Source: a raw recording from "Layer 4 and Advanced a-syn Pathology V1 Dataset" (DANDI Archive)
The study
Alpha-synuclein preformed fibrils, which seed Lewy-like aggregates, were injected into mouse primary visual cortex (V1), and neuronal calcium was later imaged there in vivo, in layer 4 at 3-6 months and in other mice at an advanced stage.

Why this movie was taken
It is one of many runs following V1 activity after injection. Live Scnn1a-Cre:GCaMP8s mouse 1845, 4 months after injection; the file does not say whether it got fibrils or was a control. The run is labelled DG, read as drifting gratings; stimulus times are not stored. Two-photon imaging of GCaMP8s, targeted mainly to layer 4 excitatory neurons; it brightens when they fire and does not label aggregates. Left: fluorescence, fixed contrast. Right: same field, dF/F against each pixel's 30th percentile in this clip, 0% (black) to +112% (white), smoothed, dim pixels damped; fine speckle is noise and embossed edges are tissue motion. Excerpt of 600 of 1500 raw frames (10 Hz), 4 averaged per frame: 150 frames, 0.4 s apart, 0-59.6 s. Rigidly aligned (largest shift 5 px); bleaching not corrected. Spatial scale not recorded; the picture may be rotated or mirrored.

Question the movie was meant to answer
During a visual stimulation run, which cells in this V1 field change in calcium signal, when, and how are the changes distributed across cells and time?

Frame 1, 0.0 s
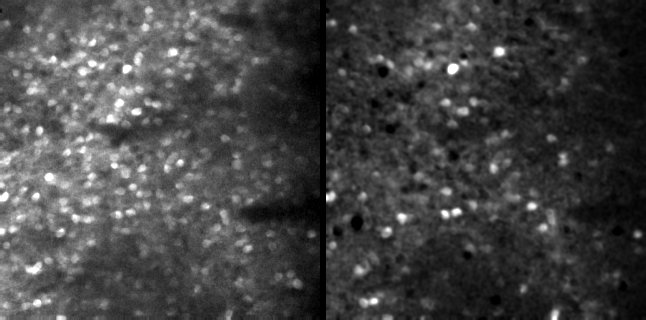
These are layer 4 excitatory neurons of mouse V1, the main cortical target of visual input from the thalamus (dLGN). In this layer, thalamic drive, recurrent excitation and local inhibition together set which cells spike, and many mouse V1 cells prefer particular grating orientations or directions. Spikes open voltage-gated calcium channels, and calcium entering the soma brightens GCaMP8s until it is pumped out and buffered, so each flash reports recent firing. Alpha-synuclein aggregates could disturb this through synaptic loss or altered excitability, but this animal's treatment is unknown and aggregates are unlabelled.

The small, tightly packed somata fit layer 4. Dark tapering bands are probably shadows of blood vessels, and the dim side may reflect shading or weaker expression, so few visible cells there need not mean silence.

At this moment activity is sparse and scattered: a few dozen somata stand well above their own baselines, including one very strong cell in the upper field and an adjacent pair lower down, while most neighbours sit near baseline. Several somata appear as black discs, below their own 30th percentile, so they should be brighter for most of the clip. Some cells were evidently already active when the excerpt began; whether a grating is on cannot be told.

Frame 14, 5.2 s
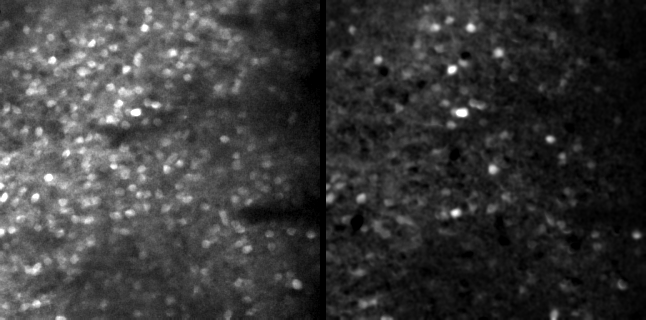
The layer 4 population is handing activity from some cells to others, not switching on or off together. One soma in the upper-middle group brightens from moderate to very strong by 3.6 s and stays there. A cell near the top rises from about 1.6 s. Two neighbours toward the dim side light up together by 0.8 s, but one fades by 3.6 s while the other lasts longer. A low cell that began below baseline is active by 3.6 s, then weakens. One of the adjacent pair drops out while its partner persists.

In other preparations GCaMP8s decays in well under a few seconds, so such plateaus probably reflect continued firing, not slow dye clearance. Staggered onsets and durations would suit cells with different orientation preferences, but spontaneous or state-related activity is equally possible without stimulus times.

Diffuse signal between somata peaks near 2.4 s and is lower by 5.2 s, perhaps reflecting declining neuropil activity, though a small focus shift could contribute.

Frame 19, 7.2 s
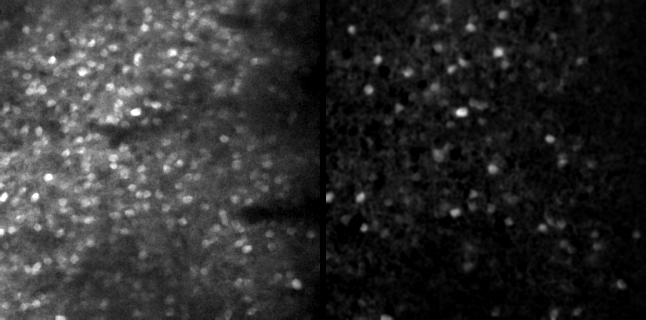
The layer 4 network keeps turning over its active cells while the brightness of the whole field swells and then drops. One very strong soma in the upper field holds until about 6.0 s, then sinks to weak by 7.2 s, presumably as its firing slows and calcium is cleared. The brightest cell, beside the central vessel shadow, stays high, so its drive evidently continues. Several others join: two upper-field somata stand out by 6.8-7.2 s, and a broader, dimmer cell with short tapering extensions appears from 6.4 s, probably a soma with proximal dendrites slightly out of focus.

The diffuse signal is raised from 5.6 to 6.4 s, then falls across the field by 7.2 s, so it fluctuates rather than simply declining. Bright tissue, dim tissue and the blood vessel shadow all follow it by about the same fraction. Neuropil firing alone would not be expected to scale all three together, so a field-wide brightness change, such as axial tissue motion, probably accounts for much of it. The turnover among compact somata is the safer sign of activity. No grating onset can be inferred.

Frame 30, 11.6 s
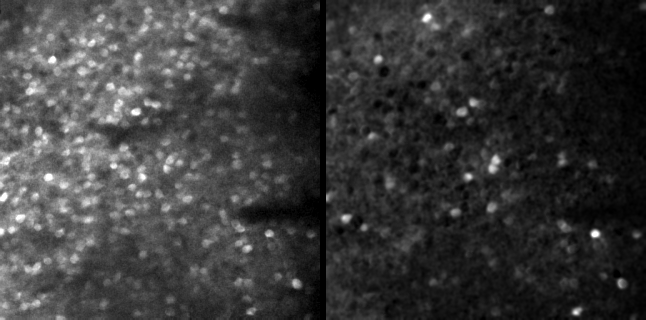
The layer 4 population passes through a lull and then recruits a different set of cells. Many somata active at 7.2-8.0 s fade by 9.6-10.0 s, including the broad cell with short extensions, which peaks near 8.0 s. From 10.0 s, a soma below the lower vessel shadow rises and becomes very strong by 10.8 s. In a central adjacent pair, the member active earlier dims and then returns, now with its neighbour. An upper-field cell also reactivates, and another near the top is strong by 11.6 s. The cell beside the central vessel shadow stays active throughout but weakens, suggesting its firing is declining.

This lull and turnover could reflect a change of grating, with differently tuned cells taking over, or a spontaneous shift in network state.

The diffuse signal rises at 8.0-8.8 s, falls, then jumps by 11.6 s, after several somata have brightened. In that jump inactive somata gain about 12% and the vessel shadow about 15% within 0.4 s, close to the background's 18%, so most of it is probably a field-wide brightness or focus change. It says little about when neuropil fires relative to somata.

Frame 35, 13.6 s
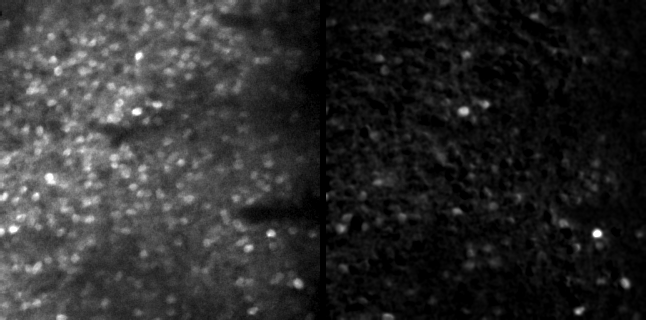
The group of layer 4 cells recruited around 10-11 s now falls quiet, leaving a few neurons still firing. The central adjacent pair and a nearby soma peak at 12.0 s, are weak by 12.8 s and lie close to baseline by 13.2 s. Within the pair, the upper cell fades first. This near-synchronous fall suggests withdrawal of shared drive, perhaps the end of a grating or a network down-shift. Because these cells dim in about a second, the longer plateaus elsewhere probably do reflect continued spiking.

The soma below the lower vessel shadow stays very strong, and the one beside the central shadow strengthens again, so my inference that its firing was declining was premature. An upper-field cell that was below its baseline at 12.0 s is modestly active by 13.2 s, so recruitment has not stopped entirely.

The diffuse signal also falls from 12.0 s. Motion texture at 13.2-13.6 s makes the last part of that drop uncertain, but the somata had already dimmed before it appeared.

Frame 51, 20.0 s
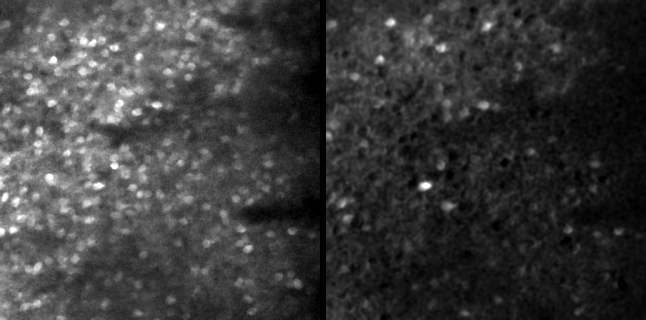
The layer 4 population sinks into its deepest lull so far, then recruits a largely different set of neurons. The cell beside the central vessel shadow fades to weak by 15.6 s, and the soma below the lower shadow outlasts it but is also weak by 18.0 s. A cell at the lower edge stays active through 16.8 s, then drops out. The long-firing cells thus stop at different times, so their plateaus were not held up by one shared drive. By 17.6-18.0 s only about seven of roughly 340 somata stand well above their baselines, against 11-19 a few seconds earlier.

Between 18.0 and 18.8 s, a central soma, one near the vessel shadow and one near the top all brighten strongly. By 20.0 s the central cell is still very strong, and more upper-field somata have joined. The diffuse glow around them also swells, but inactive somata and the vessel shadow brighten by nearly the same 12-15%, so a field-wide brightness or focus change probably exaggerates this second step. The abrupt, shared onset at 18-19 s suits a new grating or an arousal shift. It comes about 8-9 s after the previous recruitment, but two episodes cannot establish a stimulus cycle.

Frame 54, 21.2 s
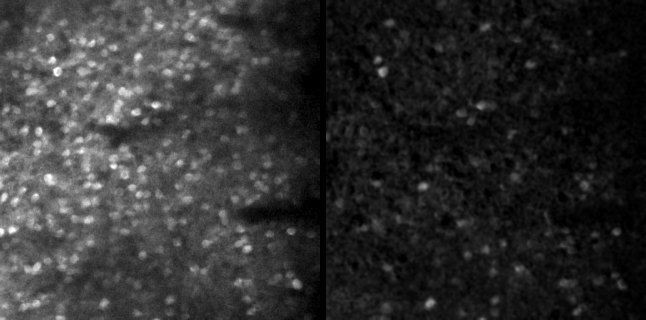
The layer 4 group recruited around 18-20 s is already winding down as a few other neurons take over. The central soma stays very strong through 20.4 s, then falls to moderate by 21.2 s. This suggests its firing slowed or stopped and its calcium is now being cleared. Several upper-field somata fade over the same second, so the shared onset was brief for many of its members, though the cell beside the vessel shadow remains active.

Recruitment continues on a smaller scale. Beside an already active upper-field neuron, a neighbour that was near or below baseline appears by 20.8 s and overtakes it by 21.2 s. A soma near the lower edge also strengthens from 20.4 s. This neighbour-to-neighbour handover fits intermixed tuning, but spontaneous firing would look the same.

The diffuse signal drops at 20.4 s, rises past its 20.0 s level at 20.8 s, most clearly in the lower field, then falls by 21.2 s. This rebound comes while the recruited somata keep fading, so the glow does not follow somatic firing. Motion texture is present, and a focus or tilt change could produce swings this fast.

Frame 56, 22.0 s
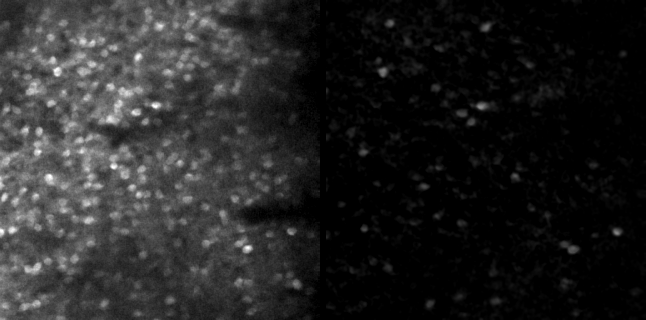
The layer 4 population stays sparse as the last of the 18-20 s group fades and single neurons fire on their own. The central soma continues down to weak, and the lower-edge soma that had been strengthening fades over the same 0.8 s. In the upper-field pair, the newly recruited neighbour peaks at 21.6 s and remains the brighter at 22.0 s, while its partner, active earlier, sinks close to baseline. The handover between them is therefore complete.

A soma below the lower vessel shadow jumps from near baseline to strong by 21.6 s, then partly decays by 22.0 s as an immediate neighbour becomes visible. Such a sharp rise and quick decline looks more like a short spike burst than the earlier plateaus. The small cluster beside the central vessel shadow remains active, as do two somata near the top.

Diffuse signal falls sharply by 21.6 s and further by 22.0 s, and this makes the field look quieter than it is. Between 20.8 and 22.0 s the vessel shadow darkens as much as the tissue and inactive somata dim by about 15%, while the number of somata standing above their own baselines hardly changes once that shared dimming is allowed for. A brightness or focus change is therefore more likely than a withdrawal of network drive, though a smaller neuropil fall may be mixed in.

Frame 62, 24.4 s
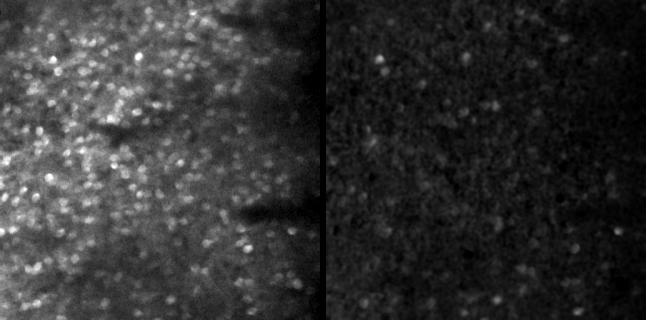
The layer 4 population stays sparse, with a few neurons firing on separate schedules. The soma below the lower vessel shadow rebounds, peaks at 22.8 s and fades to weak by 24.0 s. It therefore probably fired again, rather than giving the single short burst I suggested. Meanwhile the cluster beside the central vessel shadow winds down: its two dimmer members fade by 22.8 s and the brightest by 23.6 s, so the local drive that outlasted the earlier group has ended.

An upper-field soma near baseline at 22.0 s turns on by 22.4-22.8 s and stays moderately active. In the upper-field pair, the originally active cell that had dropped out returns and is the brighter by 24.4 s, so its activity is intermittent.

Diffuse signal dips at 23.6 s, then rises across the field by 24.4 s without matching somatic recruitment. Inactive somata brighten by about 11% and the vessel shadow by about 22% over the same interval, so this looks mainly like a change in brightness, focus or out-of-focus light and is no evidence of network input without spikes. Without stimulus times, a grating onset cannot be claimed.

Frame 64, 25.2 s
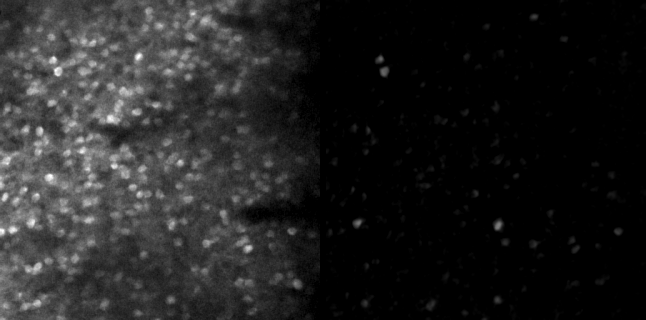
The layer 4 network recruits a handful of neurons, which keep firing as the whole field dims around them. Two well-separated somata, one in the lower-central field and one toward the brighter side at a similar level, are weak or near baseline at 24.4 s, rise by 24.8 s and stay strong at 25.2 s. In the upper-field pair, the lead passes back to the partner by 24.8-25.2 s as it strengthens, while its neighbour weakens slightly. These near-simultaneous onsets in distant cells suggest shared input reaching only a few neurons, although chance co-firing is possible. Elsewhere, an upper-field soma and one near the lower edge fade.

The diffuse rise holds through 24.8 s, then falls steeply across the field by 25.2 s. From 24.4 to 25.2 s inactive somata dim by about 15%, background by 17% and the vessel shadow by 19%. So uniform a drop is better explained by a brightness or focus change than by falling neuropil activity. The few bright somata persist through it, so their firing probably continues.

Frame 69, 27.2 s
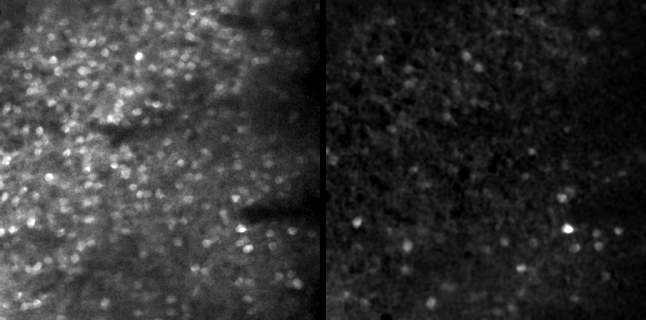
The layer 4 network shifts its activity toward neurons around the lower vessel shadow as the previous group drops out. The lower-central soma decays from 25.6 s and is close to baseline by 26.8 s. In the upper-field pair, one member fades by 26.8 s and the other is weak, while a few cells beside the central vessel shadow fire only briefly, peaking near 26.0 s.

Two adjacent somata just above the lower shadow build from about 26.0 s. A soma just below it jumps from near baseline at 26.4 s to very strong at 26.8 s and brightens further, fitting a dense spike burst. Another lower cell rises alongside them. This loose clustering could reflect shared retinotopic or local recurrent drive, but may be chance. The bright-side soma dips at 25.6 s, recovers and outlasts its earlier co-active partner, so their shared onset did not mean shared duration.

Diffuse signal rebounds at 25.6 s, dips and rises again by 27.2 s. That quick rebound strengthens the case that focus or brightness contributed to the 25.2 s collapse.

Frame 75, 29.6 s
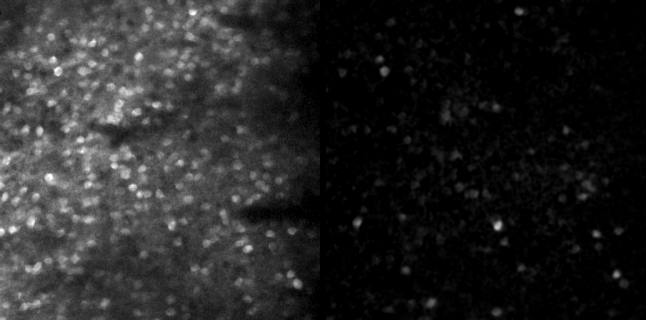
The layer 4 network passes firing from the neurons around the lower vessel shadow to other small sets of cells. The soma just below that shadow stays very strong through 28.4 s, is moderate at 28.8 s and returns to near baseline by 29.6 s, while the two just above it have already dimmed by 28.0 s. Its high signal therefore lasted about two seconds from 26.8 s, suggesting repeated spiking.

From 28.8 s, a lower-central soma rises and is very strong by 29.2 s. Near the lower edge toward the dim side, a cell peaks at 28.8-29.2 s with a weaker neighbour, then both begin to fade. A small group above the lower shadow brightens only briefly around 29.2 s. Shared input could start such near-coincident onsets in separated cells, with each cell's drive and inhibition setting its duration, though chance co-firing remains possible. The bright-side soma outlasts both sets.

Diffuse signal dips at 28.4 s, rebounds, then drops across the field by 29.6 s. Bright tissue, dim tissue and the vessel shadow again move together, so, as at 25.2 s, a brightness or focus change is the likelier cause.

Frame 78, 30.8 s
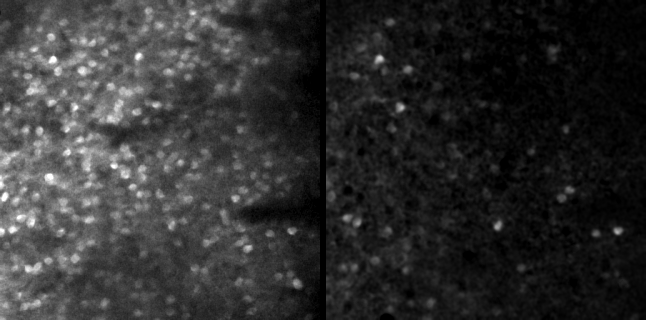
The layer 4 network goes through a brief trough, then recruits a scattered new set of neurons as the whole field brightens. From 29.6 to 30.4 s a soma near the top and one low on the dim side fade. In an upper-field pair, the upper cell overtakes its partner by 30.4 s and is very strong at 30.8 s, while the partner drops to background.

At 30.8 s another upper-field soma appears abruptly, from near its baseline to about 50% above it within 0.4 s. The long-active bright-side cell gains a firing neighbour, and two cells above the lower vessel shadow brighten together as one below it strengthens. Near-simultaneous onsets this far apart suggest shared thalamic or arousal-related input, though no grating onset is known. The lower-central soma dims only slightly, so it probably keeps spiking.

Diffuse signal jumps within the same 0.4 s, mostly on the bright side. Inactive somata gain about 7%, background 12% and the vessel shadow 12%, so a field-wide brightness or focus change explains much of the jump and neuropil at most a part. The somata that look dark are at or below their own baselines and do not decide between these. The recruitment is better judged from the few cells that rise far more than this.

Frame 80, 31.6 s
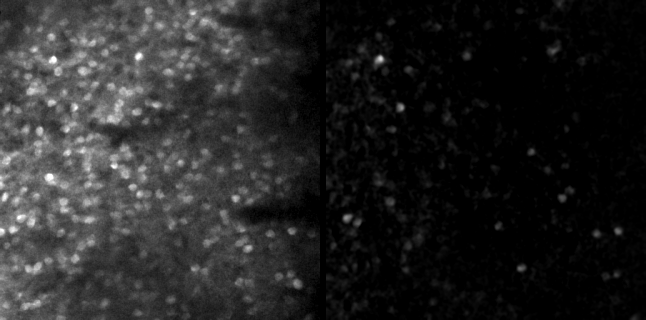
The layer 4 neurons recruited at 30.8 s begin to separate by duration as the field dims again. The upper-field soma that had just appeared is very strong by 31.2 s, then partly decays by 31.6 s, which fits a short spike burst. The upper-field neuron above it and the adjacent bright-side pair stay active, so they are probably still spiking. The lower-central soma falls to weak within 0.8 s, so its firing has probably slowed or stopped. Of the two cells above the lower vessel shadow, the upper dims first.

A few neurons move the other way: one on the bright side, above that pair, brightens at 31.2 s and holds, while a lower-field soma and one near the top strengthen by 31.6 s. Cell-specific drive and inhibition acting on a shared start would explain this mixture.

Diffuse signal is near baseline over much of the field by 31.6 s, reversing the 30.8 s rise. Background, vessel shadow and inactive somata all lose 6-10%, so this is largely a shared brightness or focus change, and modest dimming of persistent somata may not mean less firing.

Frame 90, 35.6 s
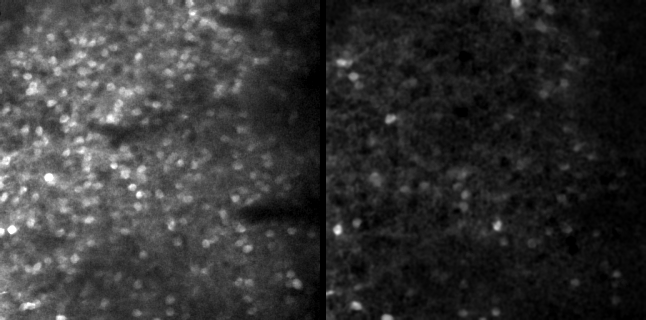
The layer 4 network replaces most of its active cells within four seconds, mainly by staggered handovers. In the upper-field pair the upper cell fades by 32.8 s as its neighbour rises, peaks near 33.6 s and is weak by 34.8 s. In the bright-side pair one member becomes very strong at 32.4 s as its partner fades, then slowly weakens. A soma below the lower vessel shadow is very strong at 32.4 s and weak by 34.4 s. The lower-central soma, weak at 31.6 s, becomes strong again by 32.8 s and stays so, peaking near 34.8 s, probably through renewed spiking; its earlier fall was only a pause. At 34.8-35.2 s a soma near the lower edge also fires a short, strong burst.

By 35.6 s several upper-field somata, one at the top and one near the bright-side margin are active, joining a lower-edge cell already on at 34.4 s. Shared input could contribute, but more cells have dropped than risen since 34.8 s once the brightening of the whole field is allowed for, so this is another change of membership and not a broad recruitment.

Diffuse signal rises at 32.4-32.8 s, falls by 33.6 s and returns by 35.6 s, with bright and dim tissue scaling together. It therefore gives weak evidence about neuropil. Motion texture at 34.4-34.8 s makes fainter somatic onsets then uncertain.

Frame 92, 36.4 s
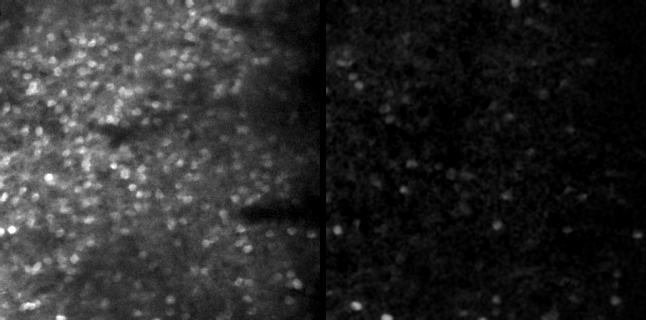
The layer 4 neurons that stood out at 35.6 s are already separating, many of them winding down within a second. The soma just above the central vessel shadow goes from strong to weak by 36.4 s, the small central group fades within 0.4-0.8 s, and the bright-side cell's neighbour drops near baseline. The bright-side cell and the lower-central soma weaken but stay visible, so their firing has probably slowed. The top soma and two lower-edge cells are better sustained.

A few neurons run against this trend. Of two adjacent upper-field cells, the lower brightens at 36.0 s and outlasts its partner. A soma below the central shadow strengthens at 36.0 s, and another just above it appears by 36.4 s.

The somatic fall is larger than the dimming around it: inactive somata, background and vessel shadow all lose only about 5-7%, a shared change that brightness or focus can explain. The cells that drop from strong to weak have therefore probably stopped firing, and their different timings point to cell-specific drive and inhibition more than to one common input being withdrawn.

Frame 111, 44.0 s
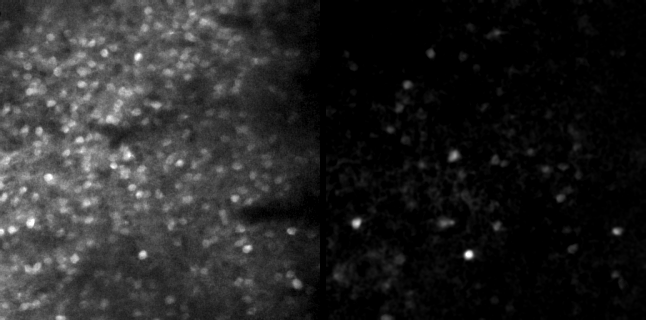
The layer 4 network reuses some neurons in separate bouts around a deep lull. The lower-central soma and another above it are both strong at 37.6 s, but the upper one lasts under a second while the lower-central soma, already active before, goes on to about 39 s. Both are weak at 40.0 s and return together, very strong at 41.2-41.6 s and declining by 42.8 s. The second, closely matched bout suggests a shared input, such as similarly tuned thalamic drive or arousal, but one match could be coincidence.

On the bright side, firing passes to the neighbour that had dropped out: it is strong at 37.6 s, weaker at 40.0 s, strong again near 40.4-41.2 s and by 44.0 s, while its partner fades.

At 40.0-40.8 s only about five of roughly 340 somata stand out, and this holds when the dimming of the field is allowed for, so the network is truly quieter here. A wider set then fires, with most neurons active near 42.4 s. One cell just above the lower vessel shadow is active from about 42.4 to 43.6 s, and one below the central shadow follows. A lower-field soma, visible from 41.2-41.6 s, doubles its fluorescence by 44.0 s, and one toward the dim side joins. An upper-field cell below baseline at 36.4 s is now modestly active.

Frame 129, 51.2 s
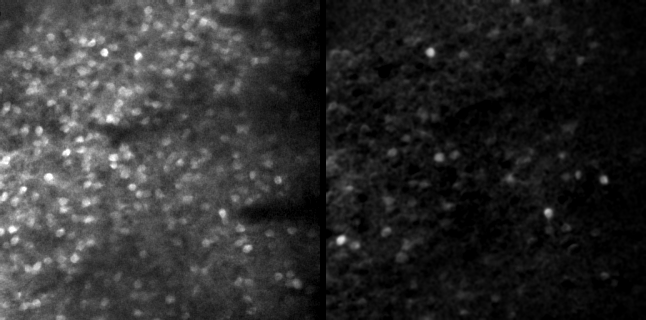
The layer 4 network keeps a few neurons firing strongly through a field-wide dimming at 46.4 s, then replaces them with mostly different cells. A dim-side soma beside the lower field bursts to nearly double its baseline at 45.6 s and decays over the next second. The very strong lower-field soma holds through 45.6 s, weakens by 46.4 s and is at background by 47.6 s, so it has probably stopped firing. At 46.4 s the field is at its darkest so far, but it recovers by 47.6 s with inactive somata gaining 23%, background 28% and the vessel shadow 27%. That trough is therefore mainly a brightness or focus change. Allowing for it, about as many somata are active at 46.4 s as in most of the preceding seconds.

Adjacent neurons then trade activity. On the bright side, one soma persists through the dimming but weakens as another just below it becomes very strong by 47.6 s. In a lower dim-side pair, the lower cell leads at 46.4 s and the upper peaks at 48.4 s. A central soma appears at 48.8 s and peaks at 49.2 s. Intermixed tuning or local inhibition could produce these handovers, as could chance.

By 51.2 s an upper-field soma, one at the tip of the lower vessel shadow and a dim-side cell are strong. Shared input could recruit such distant cells, but no stimulus can be inferred. Motion texture makes the accompanying diffuse rise less certain than these compact somatic increases.

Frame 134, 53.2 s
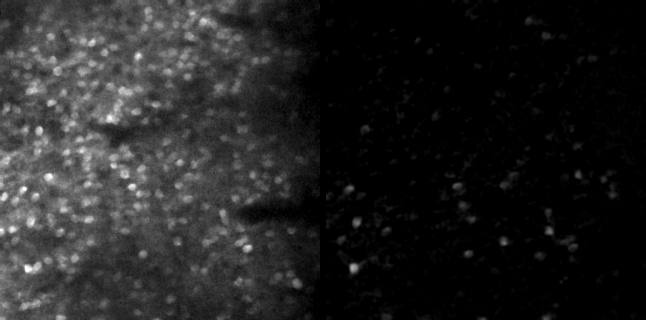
The layer 4 network withdraws the activity recruited at 51.2 s and passes what remains to neurons in the lower field. The upper-field soma and the cell at the tip of the lower vessel shadow fall first, both having lost roughly half their peak by 52.0 s. The dim-side cell and a bright-side cell low in the field last longer, weakening by 52.4-52.8 s, so a nearly shared peak again ends on separate schedules.

By 52.8 s, neighbours of some fading cells take over. A soma just below the shadow-tip cell appears, as do one above and one below the declining bright-side cell; the lower of these is the strongest in the field at 53.2 s, about 60% above its baseline. Intermixed tuning or local competition could explain this.

Diffuse signal drops in the lower half by 51.6 s, across the field by 52.4 s, and is almost absent by 53.2 s. Over the last of these steps inactive somata lose about 10%, and background and the vessel shadow about 6%, so a shared brightness, focus or tilt change is enough to explain it and a neuropil decline is not needed. The new somatic rises run against the dimming, so they probably reflect real firing.

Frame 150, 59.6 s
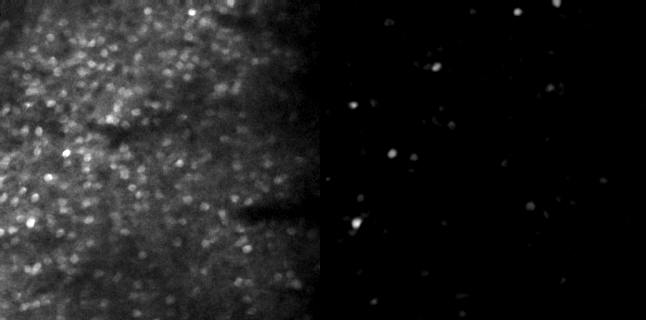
The layer 4 network goes through two clear recruitments, after a weaker rise of scattered somata near 54 s. The strongest lower-field soma fades by 54.4 s. At 56.0-56.4 s an upper-field pair and two cells toward the dim side are strong. The diffuse rise that comes with them is shared by inactive somata (about 9%) and the vessel shadow (about 11%), so it is mostly a brightness or focus change. By 57.6 s the upper pair has faded, and a mostly different central and lower-field set is active.

Between 57.6 and 58.4 s two top-edge somata and one upper-field soma switch on almost together and become very strong, with no matching diffuse swell; by 59.6 s they have weakened slightly but remain active. Their abrupt joint onset suggests shared input. The image is softer from 56.8 to 58.4 s and sharpens by 59.2 s, so a focus shift could help fainter cells appear, though hardly rises this large. A bright-side cell is active near 54 and 56.4 s, drops at 57.2 s, then is strong again from 58.0 s, so it is probably firing in bouts. The low bright-side cell that was declining at 53.2 s stays weak. Its neighbour just above, active on and off since, climbs steeply in the last second and is the strongest in the field at 59.6 s.

Across the minute, firing stays sparse and staggered, with individual cells reused. Shared input plus cell-specific drive or inhibition could explain this, but neither grating tuning nor any alpha-synuclein effect can be separated from spontaneous activity here.

